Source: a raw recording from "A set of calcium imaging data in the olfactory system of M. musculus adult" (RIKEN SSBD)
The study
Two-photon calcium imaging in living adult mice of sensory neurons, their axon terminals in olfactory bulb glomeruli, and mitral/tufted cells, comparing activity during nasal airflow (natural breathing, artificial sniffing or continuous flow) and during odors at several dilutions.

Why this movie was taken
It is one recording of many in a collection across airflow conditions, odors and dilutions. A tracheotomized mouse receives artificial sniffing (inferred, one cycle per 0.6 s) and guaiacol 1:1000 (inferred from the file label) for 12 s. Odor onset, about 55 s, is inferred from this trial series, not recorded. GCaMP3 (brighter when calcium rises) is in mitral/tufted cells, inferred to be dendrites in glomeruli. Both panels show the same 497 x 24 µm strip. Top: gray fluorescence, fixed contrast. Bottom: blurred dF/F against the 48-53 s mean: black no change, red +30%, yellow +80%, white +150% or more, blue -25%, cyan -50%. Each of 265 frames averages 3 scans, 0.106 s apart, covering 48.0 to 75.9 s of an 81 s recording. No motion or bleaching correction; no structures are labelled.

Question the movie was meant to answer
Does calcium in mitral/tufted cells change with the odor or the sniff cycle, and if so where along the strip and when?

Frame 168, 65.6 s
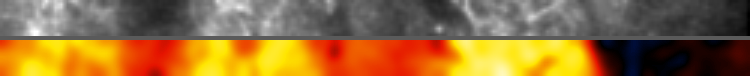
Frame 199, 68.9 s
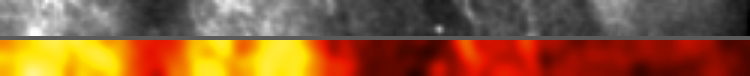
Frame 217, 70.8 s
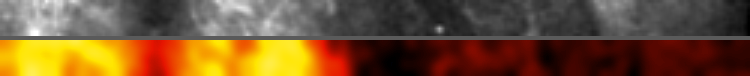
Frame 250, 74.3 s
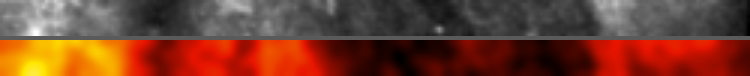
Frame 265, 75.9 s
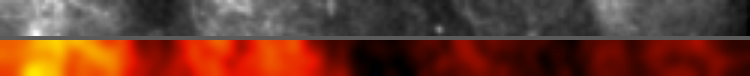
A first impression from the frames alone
Mid-strip dendrites reverse their sniff phase after odor, possibly because clean air flushes retained odor. Seen: before and during odor, mid-strip rises with the far end. From about 70 s it peaks when the far end is low, and its modulation grows from about 13% to nearly 20% while its plateau sinks. The notes favor inhibition. Inference: if guaiacol retained in the mucosa now drives mid-strip, each clean inhalation would lower odor at the receptors and desorption between sniffs would restore it, reversing the phase without bulbar inhibition. A phase-locked inhibitory volley from airflow-driven glomeruli is the rival. These make different predictions for sensory terminals.

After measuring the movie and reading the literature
After odor, one glomerulus flips its sniff rhythm
In one imaged field of a mouse olfactory bulb, a patch of output-cell dendrites that brightened with every scored air puff before and during guaiacol (118 of 118 puffs) dimmed with every scored puff from three seconds after the odor (32 of 32, four trials), but these movies cannot show why.

Untested first. The cause cannot be decided here: no sensory-terminal, glutamate, GABA-block or other-odor recording was on offer, and all four trials show one field.

What is seen. A mid-strip glomerulus-like patch (B) and a far-end patch (F) both follow the artificial sniff. B brightens with F in 50/50 sniffs before guaiacol and 68/68 during it. From 3 s after the last odor sniff it dims as F brightens in 32/32 sniffs over four trials. In the main movie its modulation goes from 23% to 34% of baseline, or 10% to 19% of concurrent brightness, while its plateau sinks. The first reader's observation is correct, except that growth mostly ends by about 5 s.

Could processing make it. Against a fixed clock B turns and F does not. Averaging three scans gives 0.106 s frames, well below the 0.6 s cycle, and cannot invert one patch. Gamma, smoothing and fixed contrast do not change sign. Measured motion is under 0.1 px and every pixel of B inverts. The excerpt stops at 75.9 s, so the return to normal is not seen, but every trial's baseline is in phase. Stimulus times are inferred; file 16, with later odor, flips later.

What it may mean. The reader proposed clean air flushing retained odor. Against its simple form, B falls and rebounds about threefold in roughly 2 s without odor in 4/4 trials, D, the strongest responder, does not invert (27/32 in phase), and A and C invert during odor (63/68 and 65/68). One argument I had used against flushing fails: late modulation no longer grows as the plateau falls in three of four trials. A sniff-locked decrement on a tonic after-response is my best guess, about 45%. Published dual imaging found M/T suppression mostly matched by lower glutamate input, which speaks against a purely postsynaptic site. Flushing about 20%, sensory saturation 15%, half-cycle delay 15%.

What is known. The nearest paper I opened, PMC6597857, reports tufted cells suppressed by clean-air inhalation. I did not find one patch switching sign after an odor. The likely source paper and the afterimage paper could not be opened, and the file label suggests the source may plot these trials.

Decisive test. Image sensory terminals of the same glomerulus after offset. Inverted terminals exclude a purely postsynaptic cause, while terminals that stay in phase or fall silent exclude flushing.

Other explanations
1. Clean air flushing retained guaiacol (the reader's idea), about 20%.
For:
- Tonic activity lasts more than 8 s, dips have the right phase, and retention is plausible (inference).
- From 5 s on, antiphase amplitude correlates with the plateau at +0.19, +0.79, +0.65 and -0.77. In three of four trials it no longer grows against the falling plateau, as flushing allows. My earlier negative correlations (-0.43 to -0.81) come largely from the first 3-5 s, when the reversal was still developing, and do not count against flushing.

Against the simple form:
- B falls then rises about threefold without odor in 4 of 4 trials; a declining retained odor needs added saturation to give this.
- D, the strongest responder, does not invert (27/32 in phase); receptor affinity could excuse it.
- A and C invert while odor is present.

2. Sensory-neuron saturation or depolarization block, about 15%. Each sniff would push over-driven sensory neurons into lower firing. It could cover A, the rebound and the antiphase. Against: B follows odor sniffs in phase 68/68. No sensory data.

3. Delayed response (slow desorption, metabolite, long latency), about 15%. Half-cycle delays are possible; delayed metabolite-driven responses are published. Against: fitted phase moves in the advancing direction through an amplitude minimum in 4 of 4 trials, also with a 1.1 s window. It cannot be excluded, because phase is ill-defined at the minimum and one frequency cannot separate a sign change from a half-cycle lag.

4. Artefact, under 5%. See full report.

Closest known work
Nearest opened: PMC6597857 (passages). Same: artificial inhalation, two-photon M/T imaging, phasic suppression by clean-air inhalation (21 of 231 superficial tufted, 2 of 89 mitral cells); notes transients just after odor from incomplete clearance. Differs: the example cell shown is suppressed by air and odor alike. What is left as new: one patch changing from airflow-excited to airflow-suppressed after an odor and back by the next trial's baseline.

Others:
- PMC8059884 (passages). Prolonged and facilitating responses; suggests sorption or clearance alters sniff coupling; argues against lateral inhibition. No post-odor reversal in the passages read.
- PMC13684750 (passages). Delayed metabolite-driven responses; no post-odor reversal in the passages read.
- PMC3432043 (passages). Respiration-linked oscillations; passages read do not show this.
- PMC6397952 (methods passages only).
- PMC5719977, PMC6826284 (opened, keyword searches returned no match).
- PMC3761593 Patterson 2013, odor afterimage (not in the open collection) and Matsumoto 2009, persistent mitral discharge (not opened, cited). Either may hold related data.
- PMC5179112 (abstract only).

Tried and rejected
- Drift of the far end's phase as the cause: at most about 35°, recovers.
- Motion (one textured patch, post-odor, at most 0.07 native px), duplicate frames (none in the main, 17 and 20 movies; file 16 output was cut off), saturation (0.05-0.06% overall).
- Reversal in only some dendrites of B: rejected, uniform map.
- 'Mid-strip' meaning D: D does not invert.
- Amplitude against plateau as a test of flushing: withdrawn. It is negative overall but not from 5 s on in three of four trials.
- Not possible here: other odors, dilutions, sensory terminals, GABA block.

